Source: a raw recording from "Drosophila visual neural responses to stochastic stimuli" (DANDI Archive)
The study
The authors altered ion channel expression in single neuron types of the fly motion-detection circuit, imaged neurons in the optic lobe of living Drosophila viewing visual stimuli, and asked how input timing relates to the speed tuning of motion detection.

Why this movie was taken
It is one of many recordings, not chosen for its content. Going by its label (T4T5_GC6f_CacRNAi), this female is a genetic control carrying a cac RNAi transgene with no target cell type. Direction-selective T4 (light edges) and T5 (dark edges) neurons express GCaMP6f, brighter as calcium rises, imaged by two-photon microscopy. Left: fluorescence at fixed contrast. Right: dF/F against each pixel's 25th percentile in this clip, from -42.5% (black) to +459.5% (white), dim pixels damped. The clip covers 0 to 59.69 s, the first 780 of 12762 raw frames, averaged in fours (about 0.31 s per frame). Times assume 13 Hz; a header saying 3 Hz was taken as an error. The stimulus and its timing are not stored. Scale and orientation are unknown. Stored frames appear motion-corrected; 77 strongly shifted raw frames were moved back, so black margins and jumps can occur. Bleaching is uncorrected. Horizontal stripes or uniform flicker are probably stray stimulus light.

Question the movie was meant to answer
Does T4/T5 fluorescence change during this minute and, if so, where and when, as distinct from movement or stray light?

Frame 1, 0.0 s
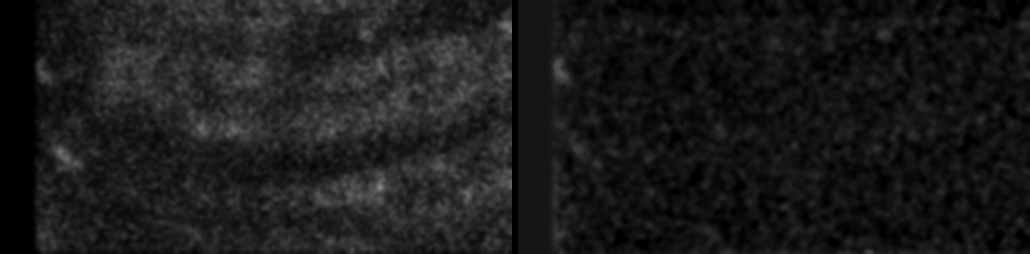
T4 and T5 neurons are at rest as the clip opens, with calcium close to its baseline. GCaMP6f outlines curved, banded neuropil with a darker strip between bands, but dF/F is almost uniformly low, and the close-up shows only fine speckle with no coherent active patch.

From other work, T4 dendrites in the medulla compare inputs from neighbouring columns that carry light-edge signals, and T5 dendrites in the lobula do the same for dark edges. Differences in input timing make each cell prefer one direction of motion. Both types send axons to the lobula plate, where terminals sort into four layers by preferred direction. The bands here are probably such terminal layers, although the frame alone cannot exclude dendritic neuropil or separate T4 from T5.

The wider study alters channels in single cell types to test how input timing sets speed tuning. *cac* encodes the pore-forming subunit of a voltage-gated calcium channel needed for transmitter release; with no target cell type, this control's circuit should be intact. Motion in the preferred direction should then raise calcium in matching terminals.

One small spot beside the blank margin is modestly above baseline. A shifted bright structure could explain it as well as activity, so I would not call it a response.

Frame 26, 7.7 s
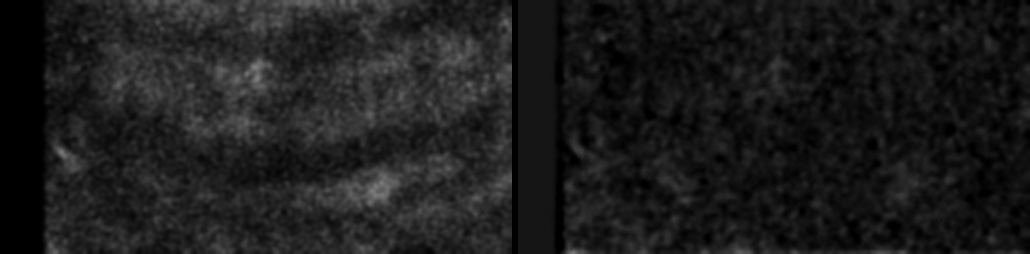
T4 and T5 neurons stay close to baseline calcium for these first 7.7 s. The banded neuropil keeps its pattern, and dF/F shows no patch or layer rising and staying up. In other work, steady light or non-preferred motion depolarises these cells little, and because voltage-gated calcium entry is steeply nonlinear, small voltage changes barely register in GCaMP6f. The quiet probably means that no effective preferred motion has reached the imaged cells, but without the stimulus record a weak response cannot be excluded.

By 7.7 s, GCaMP6f is slightly brighter in a patch of the lower band and a spot in the upper one. Both are faint and coincide with a shift of the tissue, so they could be local calcium or a change in which terminals lie in the imaging plane.

The bright process beside the margin leaves crescents in dF/F that come and go as it shifts, as movement would. The opening spot there is also gone, which favours movement over activity.

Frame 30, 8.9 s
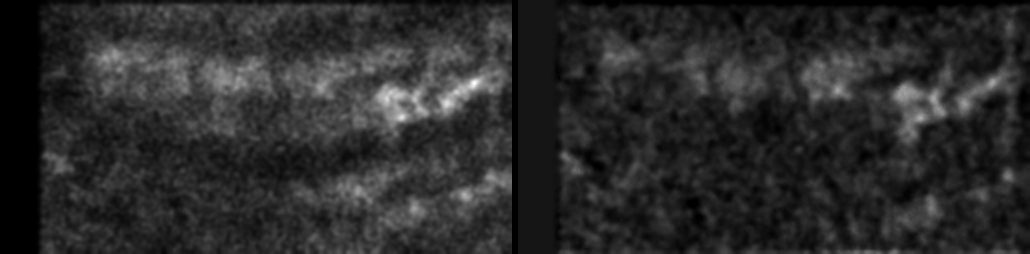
T4 and/or T5 neurons now become active, with calcium rising in separate groups of processes within about a second. GCaMP6f first brightens in a patch of the upper band, strongest around 8.3 s, and that patch weakens while a cluster and thin strip along the band's lower edge climb to their highest by 8.9 s. More patches along the upper band and small spots in the lower band join later.

From 8.0 s a weak, even brightening is added to bands and dark strip alike. Calcium confined to T4/T5 processes would not add the same amount everywhere, so this is probably stray light from a screen that is getting brighter. The neuronal patches stand well above it and follow the bands. Although the tissue also shifts, displacement alone would hardly make patches grow and fade at different times.

Because neighbouring terminals represent neighbouring points in visual space, the staggered onset probably reflects the stimulus reaching different receptive fields in turn. If the screen is indeed brightening, light-edge T4 cells are the likelier responders. The two strips may be layers with different preferred directions.

The faint upper-band spot at 7.7 s now looks like the start of this response; the lower-band patch did not grow similarly.

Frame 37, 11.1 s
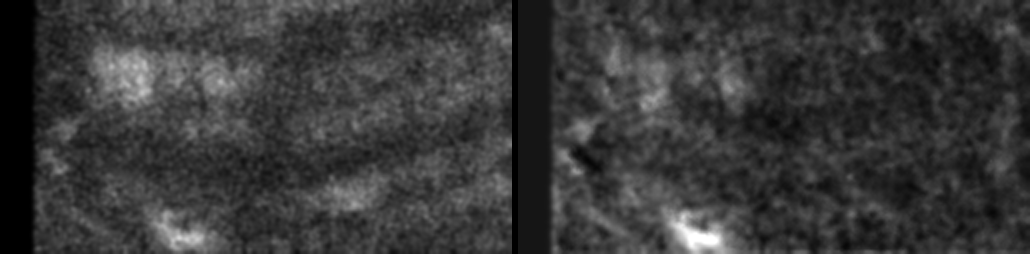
A second group of T4 and/or T5 neurons takes over from the first. The earlier upper-band cluster and strip become diffuse by 9.8 s, and most of that activity is gone by 10.5 s, while a lower-band spot peaks near 10.2 s and fades over the next second. The new group starts at 10.2 s, when a curved process beside the margin brightens strongly. Calcium then rises at the near end of the upper band and in an oblique strip that probably continues the curved lower band.

Along that strip, GCaMP6f is brightest beside the margin at 10.2 s, a little farther along at 10.5 s, and strongest at the far end by 11.1 s, when the starting end has dimmed. Upper-band activity also spreads away from the margin, more weakly. This ordered advance resembles an edge crossing neighbouring receptive fields, with each terminal's calcium decaying after it passes; two bands active together could be two layers or cell types.

The even background keeps climbing meanwhile, and by 11.1 s the quiet strip is about twice as bright as at rest. That is probably stray light from a brightening screen, so the edge is more likely light than dark and T4 the likelier responder.

The thin dark sliver at the margin is displacement, but a shift would not make the patch travel and intensify.

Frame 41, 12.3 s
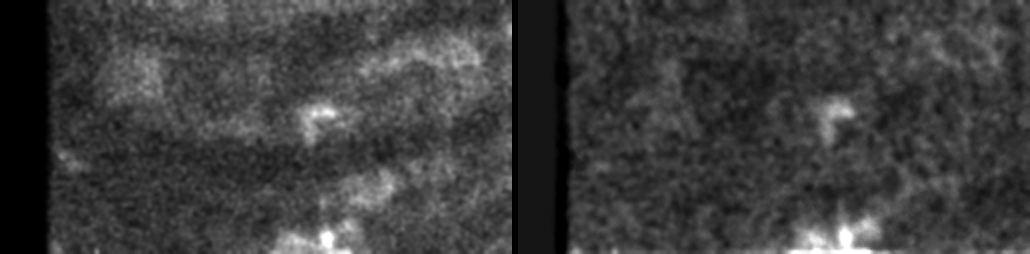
T4 and/or T5 activity keeps passing along the lowest strip, while a new group of processes switches on in the upper band. Near the margin, the earlier upper-band calcium fades by 11.7 s. In the lowest strip, GCaMP6f brightness advances steadily away from the margin along the field's lower edge, and each stretch dims within about a second. Its advance far exceeds the small tissue shift at 12.0 s, supporting sequential recruitment of neighbouring terminals by a moving edge.

At 12.0 s a faint spot appears on the upper band's lower edge, and by 12.3 s it is a bright, hooked patch, possibly part of one or a few arbors. It lies roughly opposite the lower activity, across the quiet dark strip, so both sites may represent similar points in visual space.

The far upper band also brightens at 12.3 s, but its dF/F is weak, so a change of imaging plane may contribute. The travelling activity runs below the lower band, so my earlier suggestion that it continues that band may be wrong; it could be a separate layer.

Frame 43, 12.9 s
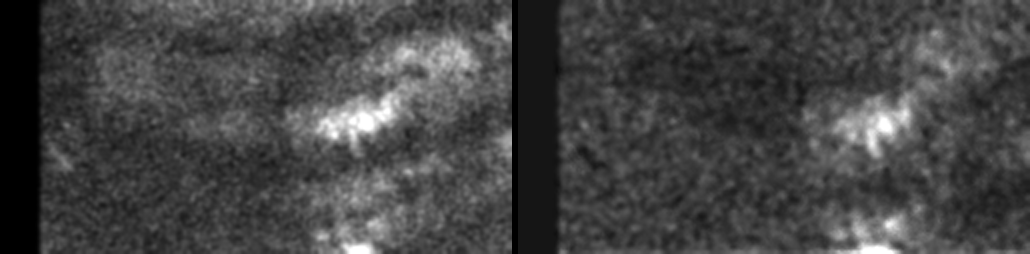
The upper band's T4 and/or T5 neurons recruit more processes as calcium in the lowest strip starts to wane. By 12.6 s the hooked patch has given way to a broader, softer one. By 12.9 s GCaMP6f is strongest farther along the band, with a short side branch and a weaker extension toward the band's far end. The branch lies well beyond the earlier hook, so it is probably a different process. The tissue drifts slightly toward the margin, opposite to this advance, so movement cannot explain it.

The lowest strip's activity also moves away from the margin, then weakens except at the field's edge, where it may continue out of view. Parallel travel in both places suggests matched visual maps following the same motion. It weakens my earlier idea of layers with different preferred directions, at least opposite ones; dendrites and terminals of the same cell type, in different neuropils, are another possibility.

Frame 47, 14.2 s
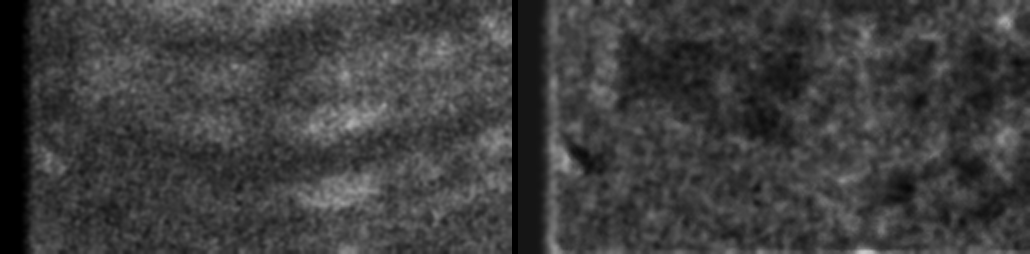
T4 and/or T5 activity largely subsides as this wave ends, although one site does not return fully to baseline. In the upper band, the broad bright cluster shrinks by 13.2 s to a core and a spot near the side branch's tip, and the core loses about two thirds of its peak by 13.8 s. It then stays moderately raised through 14.2 s. The lowest strip fades over the same second. The fast part of this decline fits excitation ending, with calcium being cleared and GCaMP6f releasing it; the residual core probably marks arbors that still receive input.

One late group is active at the lower band's far end: a patch appears at 13.2 s, peaks near 13.5 s and is weak by 14.2 s. A smaller spot at the upper band's far end rises slightly later. Both lie farther from the margin, so they probably represent the next receptive fields reached by the motion.

The even background has stopped climbing and holds at more than twice its resting level in the gaps as well as the bands. The screen has probably reached a steady, brighter state, and this uniform dF/F is not neuronal.

The tissue has shifted toward the margin, producing the bright rim and the paired light and dark marks there. That offset persists while the far patch fades, so movement alone cannot explain the patch.

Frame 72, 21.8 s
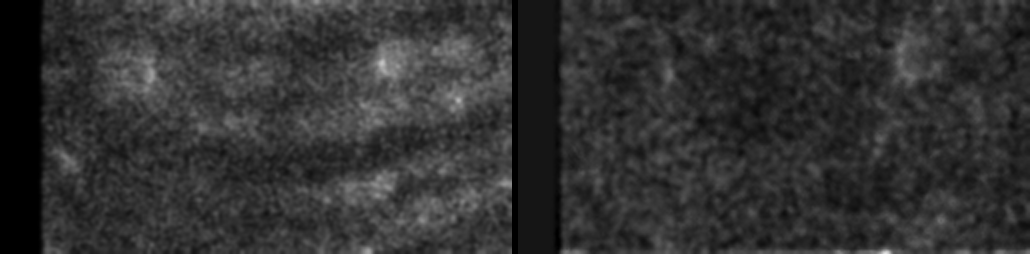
T4 and T5 neurons are mostly quiet for these 7.6 s, with no second travelling wave, although the whole field stays brighter than at the start. The added brightness is nearly equal in bands and gaps and unrelated to how much GCaMP6f lies there, so it is probably stray light from a steadily lit screen and not a calcium plateau. Steady light without motion would explain why these motion detectors rest.

One site differs. A small patch on the upper band's lower edge, where the previous wave peaked, stays roughly 40% above its dark-period level beyond the background from 15 to 21 s. It could be a few arbors with lasting calcium from continued input or a sustained response to light, though a small focus change is possible.

The light background starts to fall near 21.5 s, so the screen is probably dimming. Around then, from 21.2 s, small patches brighten in the far upper and lower bands, and by 21.8 s a compact upper-band patch and a fainter streak nearer the margin have joined. GCaMP6f rises there while the background falls, so the dF/F display understates them. The tissue has moved away from the margin since 21.2 s, but only back to its usual position, so these are probably the first responses to the new stimulus.

The paired light and dark marks beside the margin come and go with the tissue's position, confirming that they reflect movement.

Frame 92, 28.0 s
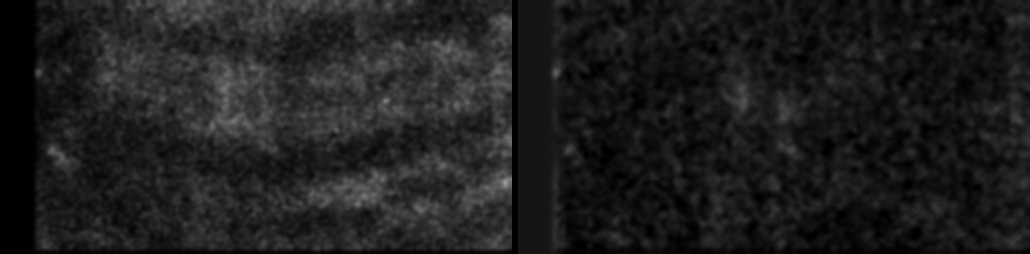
T4 and/or T5 neurons respond again with an ordered wave away from the margin, weaker than the first. At 22.5 s a spot beside the margin and the near end of the upper band brighten. By 23.1 s GCaMP6f is high along that end and in an oblique strip opposite, and both move outward: the upper-band activity is faint by 24.0 s, while the lowest strip's peak travels along the field's lower edge to the far end by about 26 s, covering roughly a fifth of the imaged width per second. The faint streak at 21.8 s lay at this group's edge and was probably its start. The far patches of 21.8 s persist to about 22.8 s and then fade.

Far upper-band patches join at 25.2-25.5 s and a small spot there is bright at 25.8-26.2 s, about when the lowest strip's activity reaches the far end. The tissue shifts several times, but not steadily outward, so it cannot carry this sequence.

The even background falls throughout and is nearly back to rest by 28.0 s. The screen is therefore probably darkening, which makes a dark edge and T5 the likelier cause, whereas the first outward wave came as the background rose. Both waves use the lowest strip, as expected if T4 and T5 with the same preferred direction share a terminal layer (PMC5582866).

By 28.0 s only faint mid-band patches remain, too weak to call a response.

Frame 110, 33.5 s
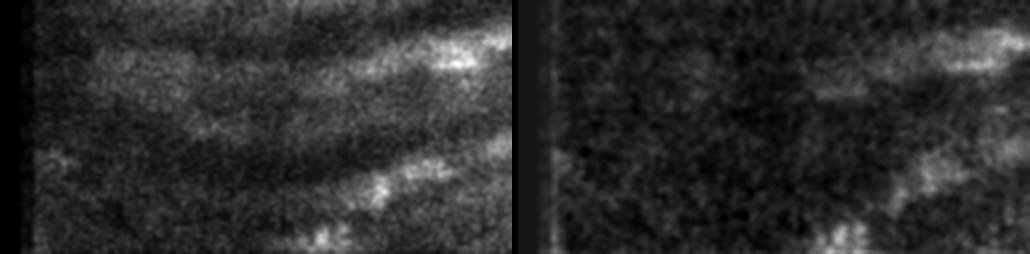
T4 and/or T5 neurons stay near baseline calcium until about 32 s, then many respond together. At 32.6 s a small spot rises in the lowest strip at the field's edge; by 33.5 s it is a bright cluster. From 32.9 s GCaMP6f also rises at the far ends of the lower and upper bands, at first only near the field's outer edge. By 33.5 s this activity extends inward along both bands. The near-margin half stays mostly quiet. The tissue moves the other way between 33.2 and 33.5 s, so displacement cannot explain this spread.

The even background also begins to rise near 32.5 s, in bands and gaps alike. This probably marks a brightening screen, favouring a light edge and T4; the bright strips stand far above it and are not stray light.

In the upper band, calcium rises mainly along the upper edge while the neighbouring strip stays weaker, so this band probably contains sublayers with different preferred directions. The entry from the far ends suggests motion starting in that part of visual space and heading toward receptive fields represented nearer the margin.

The lowest cluster now lines up obliquely with the active lower band, reopening the possibility, doubted at 12.3 s, that they form one layer.

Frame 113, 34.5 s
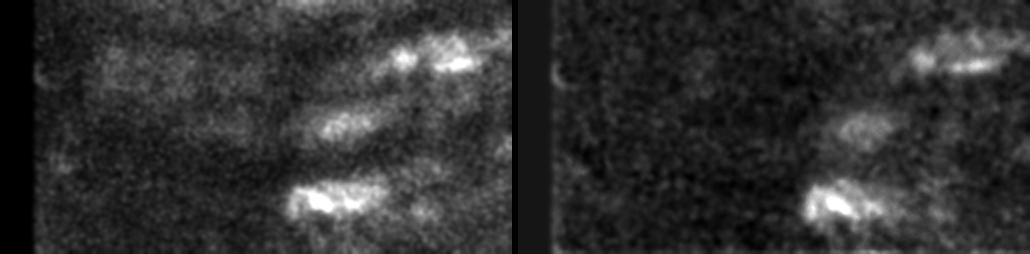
T4 and/or T5 activity now advances toward the margin, opposite to the first wave, so motion in another direction is probably crossing their receptive fields. In the lower band, two discrete processes brighten at 33.8 s, then GCaMP6f is strongest progressively nearer the margin at 34.2 and 34.5 s, as the stretch behind dims. The upper band's activity also extends toward the margin by 34.2 s, though a farther spot is strong again at 34.5 s, so its order is less clear. The resting bands barely shift, which rules out movement as the main cause.

A separate strip along the upper band's lower edge, weak until 33.8 s, now rises beside the lower-band patch. Its separate timing supports sublayers, and matched positions suggest shared points in visual space.

The lowest cluster vanishes by 34.2 s while the lower band lights up alongside it, so my suggestion at 33.5 s that they form one layer now looks less likely. Layers with opposite preferred directions become plausible again.

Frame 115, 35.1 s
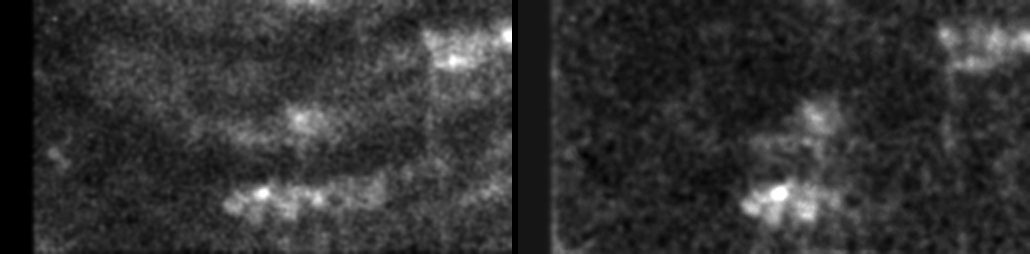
T4 and/or T5 activity keeps sweeping toward the margin, as expected if an edge is still crossing neighbouring receptive fields. In the lower band, GCaMP6f's brightest site becomes an arched process at 34.8 s, then a compact spot with lobes nearer the margin at 35.1 s, while the stretch behind dims. The strip along the upper band's lower edge advances in parallel but more weakly, with a faint extension ahead of it. The changing shapes suggest successive arbors being recruited, and the tissue shifts too little to carry activity this far.

The far upper band does not follow: its spot nearest the margin fades by 34.8 s and activity persists farther out, brightest at the field's edge by 35.1 s. This weakens the earlier hint that it advanced too, and fits a sublayer with another preferred direction.

A thin neurite now links that far group across the quiet strip toward the lower band, with slightly raised dF/F. It is probably an axon or connecting fibre carrying calcium, though a plane change could also reveal it.

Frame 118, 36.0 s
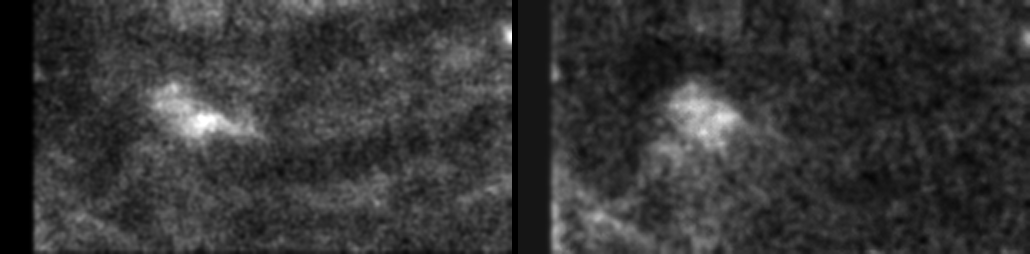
T4 and/or T5 activity continues toward the margin, but its strongest response passes from the lower band to the upper band. By 35.4 s GCaMP6f has risen in a new upper-band spot nearer the margin, opposite two shrinking lower-band processes. By 35.7 s this spot has become a broad oblique patch that moves farther toward the margin by 36.0 s, while the lower band fades except for weak activity beside the patch. The resting bands barely shift, so this still looks like sequential recruitment by a moving edge.

The far upper-band group fades by 35.7 s, leaving a spot at the field's edge. The linking neurite's dF/F falls with it, favouring calcium in a fibre. A faint strand also bridges the paired sites at 35.4 s, so axons probably cross the quiet strip there too.

An oblique process in the lowest strip beside the margin brightens at 35.7 s and remains. It lies near where that strip's earlier advance began, but the brighter rim leaves movement or a plane change possible.

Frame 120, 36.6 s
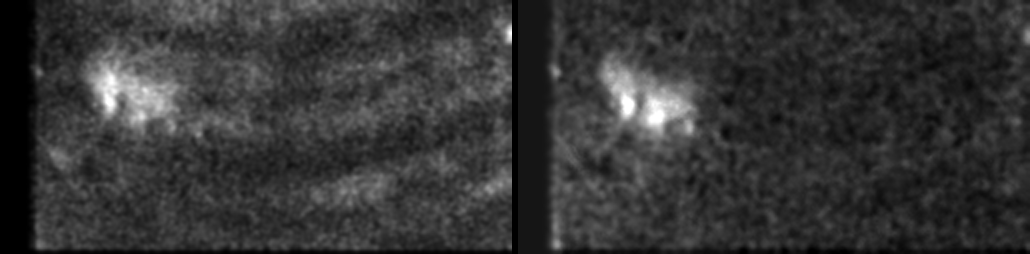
T4 and/or T5 activity keeps moving toward the margin along the upper band, recruiting separate arbors in turn. By 36.3 s GCaMP6f's dF/F has concentrated into a compact, lobed patch nearer the margin, with only faint signal beyond it. By 36.6 s that faint area holds a bright, elongated process, separated by a narrow dark gap from the older patch, which is still active but dimming on its far side. The gap suggests two neighbouring terminals or terminal groups, with calcium in the first outlasting the edge's arrival at the second. The tissue shifts slightly at 36.3 s and returns by 36.6 s, while activity continues forward, so movement cannot explain it.

The lower band's weak companion fades, leaving the upper band to carry the response. The oblique process in the lowest strip has also gone, although the margin is back near its 36.0 s position. A simple sideways shift is therefore less likely, but a brief calcium rise and a plane change both remain possible.

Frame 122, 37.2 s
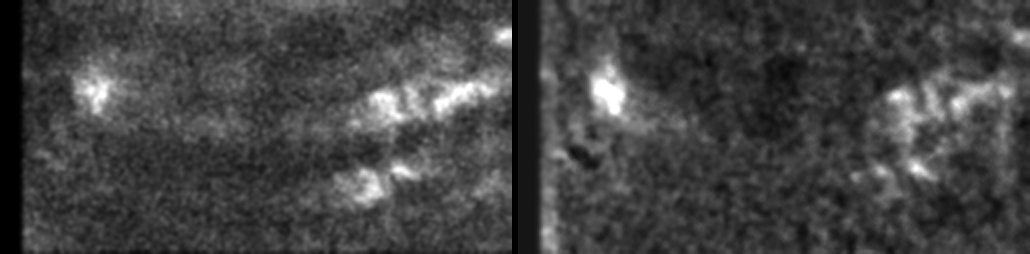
The sweep toward the margin is ending in these T4 and/or T5 neurons, while a new group switches on near the far end of the field. Near the margin, the older patch fades by 36.9 s and leaves one compact process, still high in dF/F at 37.2 s. That process stays the same distance from the margin, so its last small displacement is tissue shift and not a further advance.

At the far end, GCaMP6f rises along the upper band's lower edge at 36.9 s, when the tissue has barely moved. By 37.2 s this strip has separate bright arbors, with two active processes opposite them in the lower band. Both bands were recruited near here around 34.5 s, so a second motion input has probably reached the same receptive fields; its direction is unresolved.

Faint raised dF/F between the bands supports fibres crossing the quiet strip, though the shift may contribute. It does explain the dark mark beside the margin and probably the clearer spot at the field's far edge.

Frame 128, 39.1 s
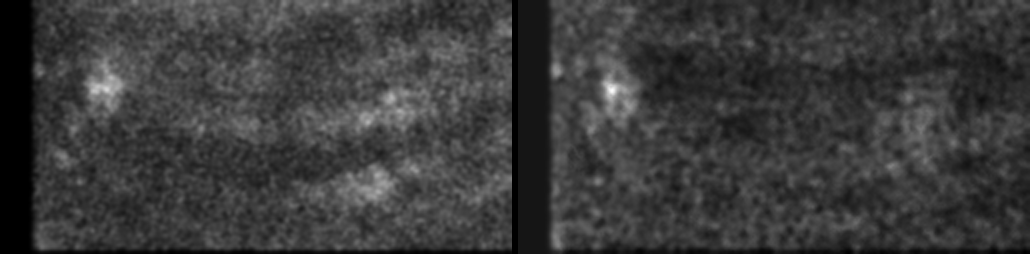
The far T4 and/or T5 group holds its activity in place for about a second and then declines steeply, without starting another sweep. By 37.5 s GCaMP6f is at or near its strongest in separate arbors of the upper band's lower edge and in two lower-band processes. The same arbors stay active through 38.2-38.5 s, then fall to about a quarter of their peak by 39.1 s. The even background stops rising near 37.5 s, so these arbors remain active after the screen has probably finished brightening. Because calcium falls so quickly once the decline begins, the plateau probably needed continued excitation, perhaps slow or repeated motion within the same receptive fields, or a response to the light itself. The arbors nearest the margin fade last and keep a weak residual signal at 39.1 s, not enough to give a direction.

At 37.5 s thin processes extend from active arbors into the quiet strip and below the lower band, further support for calcium in connecting fibres.

The compact process near the margin dims but is still active at 39.1 s, about 2.5 s after it was recruited. Its input probably persists, although slower calcium clearance is possible. The small late tissue shift cannot explain one group collapsing while this process remains.

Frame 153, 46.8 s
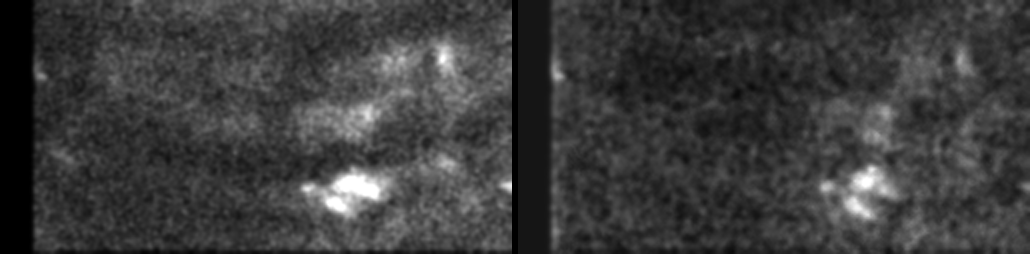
T4 and/or T5 neurons are mostly quiet for several seconds, then respond strongly again in one part of the visual map. The compact process near the margin dims by 40.3 s and is near baseline by about 42 s. This gradual fall, unlike the far group's steep one, suggests waning input or slower calcium clearance in that arbor. A patch on the upper band's lower edge stays roughly 40% above its dark-period level from 40 to 45 s, at the same site as during the earlier bright period at 15-21 s. It may be a sustained response of a few arbors to light.

Otherwise the raised dF/F until 45.5 s is uniform across bands and gaps, as stray light from a steadily lit screen would be. The tissue shifts back and forth in this time without making patches that resemble a response.

At 45.8 s calcium rises at the lower band's far edge and in the far upper band, then in spots farther in at 46.2 s. By 46.8 s GCaMP6f is very bright in a lobed lower-band cluster nearer the margin, with weaker activity opposite it in the upper band. The activity has therefore entered from the far end and is heading toward the margin, like the sweep at 33-36 s. The background is starting to fall rather than rise, so a dark edge and T5 are the likelier cause this time, and the same lower band would then serve both edge polarities for one direction.

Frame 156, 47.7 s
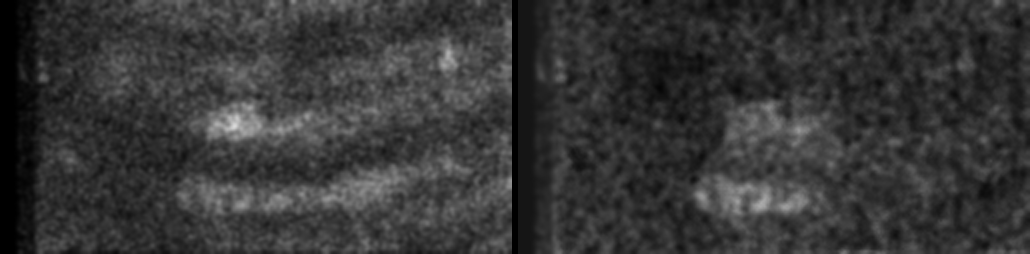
T4 and/or T5 activity now sweeps toward the margin again, so the response at 46.8 s was probably the start of motion crossing successive receptive fields. In the lower band, the bright cluster gives way to a softer group nearer the margin at 47.1 s, a compact core farther on at 47.4 s, and an elongated patch beyond that by 47.7 s. The original site is back near baseline within about a second. Upper-band activity advances roughly alongside, less evenly. The tissue shifts back and forth, which may blur the last patch but cannot carry it this far.

As the wave spreads, its peak dF/F falls, perhaps because each arbor is excited more briefly or less effectively. The two bands travelling together fits matched visual maps and a shared preferred direction, and weakens the idea that they are opposite-direction layers.

The far upper-band spot peaks at 47.1 s and soon fades without advancing, so it is probably a separate local response.

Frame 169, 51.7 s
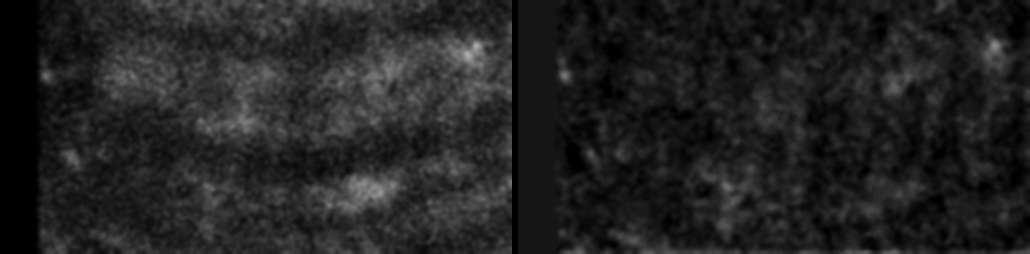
T4 and/or T5 neurons complete the sweep toward the margin, then most fall quiet while a few far sites respond again. At 48.0 s both bands hold bright compact patches, and by 48.3 s calcium is high in a two-lobed process on the upper band's lower edge and in an oblique lower-band patch opposite. By 48.9 s both sites have faded, the upper one to a weak residue, and GCaMP6f is strong in a broad cluster at the upper band's near-margin end, where the lower band has no matching response. The cluster is faint by 49.8 s. These high peaks contradict my suggestion at 47.7 s that the wave weakens as it spreads; its strength probably varies with the arbors reached. The tissue shifts away from the margin, so movement cannot explain the advance.

The even background falls steeply from about 48.6 s and is near rest by 51.7 s. The screen is thus probably darkening, which supports a dark edge and T5 as the source of this sweep.

A separate far group also responds in both bands from 48.0 s, so another input has probably arrived there. Its upper-band patch is nearly gone by 48.9 s; its lower-band process fades more slowly and brightens again near 50.8 s.

At 49.8 s a neurite crosses the quiet strip below a newly active far upper-band spot. Its dF/F fades by 51.7 s as the spot weakens, again suggesting calcium in a connecting fibre, although a plane change remains possible.

